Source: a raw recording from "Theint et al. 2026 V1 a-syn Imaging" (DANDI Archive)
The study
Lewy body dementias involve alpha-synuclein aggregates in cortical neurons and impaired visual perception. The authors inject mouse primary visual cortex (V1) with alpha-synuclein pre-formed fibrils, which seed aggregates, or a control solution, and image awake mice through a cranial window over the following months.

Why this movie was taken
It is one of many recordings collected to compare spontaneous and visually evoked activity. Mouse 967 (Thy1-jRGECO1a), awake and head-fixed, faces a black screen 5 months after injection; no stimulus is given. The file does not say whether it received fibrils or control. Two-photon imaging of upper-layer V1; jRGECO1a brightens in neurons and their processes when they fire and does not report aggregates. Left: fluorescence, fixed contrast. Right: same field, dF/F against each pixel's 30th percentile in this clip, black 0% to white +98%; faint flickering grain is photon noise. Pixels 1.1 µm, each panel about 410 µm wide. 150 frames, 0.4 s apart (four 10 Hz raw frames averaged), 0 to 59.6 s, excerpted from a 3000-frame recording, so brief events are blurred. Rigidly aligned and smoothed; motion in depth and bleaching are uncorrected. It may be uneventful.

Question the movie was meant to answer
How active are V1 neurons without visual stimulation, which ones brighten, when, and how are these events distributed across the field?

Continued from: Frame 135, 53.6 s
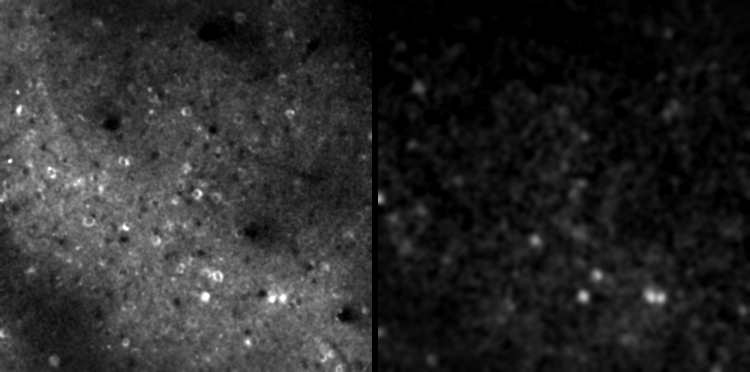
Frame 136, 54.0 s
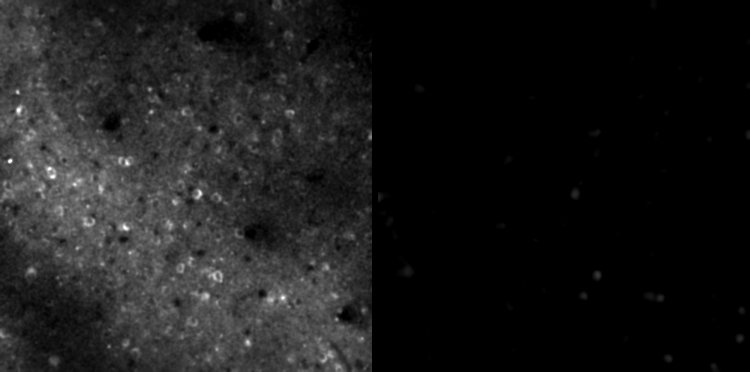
V1 falls nearly silent within 0.4 s, as shared neuropil activity collapses and the active neurons dim with it. The whole field loses about 15% of its brightness. If this were a depth shift or haemodynamic absorption, small static puncta should dim too, but they hold their brightness, and the ring and vessel pattern, compared at matched brightness, is much as it was at 53.2 s. The signal that disappears is therefore mostly calcium-dependent sensor fluorescence in axons and dendrites, and a synchronous end to a wave of input is the likeliest cause. The fall is about as fast as the fastest somatic decays in this recording and quicker than jRGECO1a's usual half-decay of about 0.4 s in V1 (PMC4846379), so a small optical contribution cannot be excluded. The field drops below the displayed baseline partly because the recording has slowly dimmed, so that level does not mean less than resting calcium.

The losses are uneven, which also suggests cells clearing calcium at different stages. The left-of-centre soma nearly disappears, and in the lower-right pair the left cell loses more than its neighbour. The lower cell of the lower-central pair drops below the upper one. A central soma, faint before, stands out against the darkened field; it may be firing weakly, but the darker surroundings could expose it equally well.

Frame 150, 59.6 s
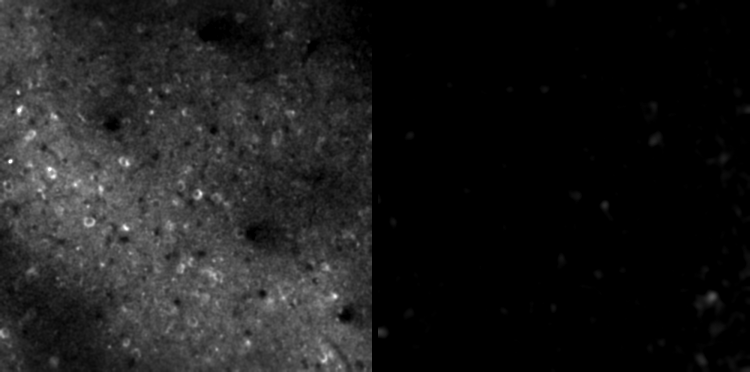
V1 reaches its darkest state at 54.4 s, emerges through brief bursts in separate neurons and ends the clip nearly silent again. At 54.8 s most of the cells left at 54.0 s are faint or gone, while a left-of-centre soma and a few near the bottom margin brighten. Neuropil calcium rises in the upper left at 56.0 s with several moderate central somata. An upper-centre neuron is intensely bright and filled at 56.8 s but cleared by 57.6 s. A lower-central soma is active at 57.2 and 57.6 s. An upper-right cluster, one cell of which is faintly active at 54.4 s, builds from 57.2 s, is strong at 57.6 s and passes to other nearby somata at 58.0 s, perhaps through shared local input.

At 58.8 s neuropil is raised widely with almost no strong soma, again separating background from somatic firing. By 59.2 s the field has dimmed by about 8% without static puncta dimming, and at 59.6 s activity persists mainly along the right side, where a lower-right soma brightens.

Across the minute, spontaneous firing is sparse, dispersed and mostly staggered, and it thins out: on average about four strong somata are active at a time in the first 40 s and about two in the last 20 s. Why it wanes is not shown. Without the treatment or a comparison animal, it cannot be linked to aggregates.

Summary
Upper-layer V1 pyramidal neurons fire spontaneously through a small, changing set of cells. Spikes admit calcium, jRGECO1a brightens, and the signal fades as calcium is cleared; neuropil pools signals from many axons and dendrites. Scattered somata are active at 0.0 s, and broader recruitment at 4.8 s dissolves into individually timed firing. A central soma bursts at 6.8 s against quiet neuropil, then returns more weakly at 9.2 s. A soma right of centre fires from 9.2 to about 13 s and again with a neighbour at 14.8–15.2 s, but the two stop separately. Later bursts include an upper-right soma near the top margin at 20.8 s, lower-right somata at 24.8 and 27.2–28.4 s, another upper-right soma at 36.4 s, a left-hand soma at 38.4 s, and a staggered sequence at 52.0–53.6 s. Lulls at 23.6, 29.6, 41.2, 54.0–54.4 and 59.6 s separate these episodes. Static puncta do not dim with the field in these lulls, so they probably reflect falling neuropil calcium. Shared input or arousal may drive the broader rises, but neither was measured.

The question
Partly answered. Spontaneous firing is sparse: of about 110 somata that brighten strongly at least once, typically three and at most 13 are active together. They are dispersed; cells closer than 80 µm are only very weakly correlated. Firing is mostly staggered, and many cells return in separate episodes. The clearest frames are 6.8 s (central soma), 10.0 s (right of centre), 20.8 s (upper right, near the top margin), 24.8 s (lower right) and 36.4 s (upper right). Only 28.0–28.4 s exceeds the number of active cells expected by chance, and the imaged plane shifts then, as it does around 4.8 s, so true synchrony remains uncertain. Activity roughly halves in the last 20 s. Spike rates are unresolved because brief events are blurred. Nothing here tests visual responses or an effect of aggregates.

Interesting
Somatic bursts and neuropil are only loosely coupled: the number of active somata follows neuropil weakly (correlation about 0.3), the central soma peaks at 6.8 s in quiet neuropil, and neuropil rises at 58.8 s with almost no strong soma. Local or intrinsic drive may trigger bursts, while neuropil may reflect longer-range input. Confidence is moderate. Imaging labelled axons alongside somata would test this.

The neuropil swings by 10–15% across the whole field, sometimes within 0.4 s, for example at 15.2, 23.6, 52.0 and 54.0 s. Small static puncta do not follow these swings, here or in three other recordings of the dataset, two from this mouse, which argues against changes in light, blood absorption or depth. I am fairly confident that calcium is involved, but not of what drives it; a small optical part remains possible. Pupil and running records plus a calcium-insensitive fluorophore would settle this. The field also dims by about 15% over the minute, more than the puncta do, so "below baseline" late in the clip partly reflects this drift, from bleaching or falling tonic calcium.

The puncta themselves, on the left and in the upper field, stay bright from 0.0 to 59.6 s without matching dF/F events. They could be sensor accumulated in lysosomes, known for jRGECO1a in V1 (PMC4846379) and in Thy1-jRGECO1a lines (PMC6181368), or lipofuscin; identity is a guess. LAMP1 staining and spectral imaging would test it.

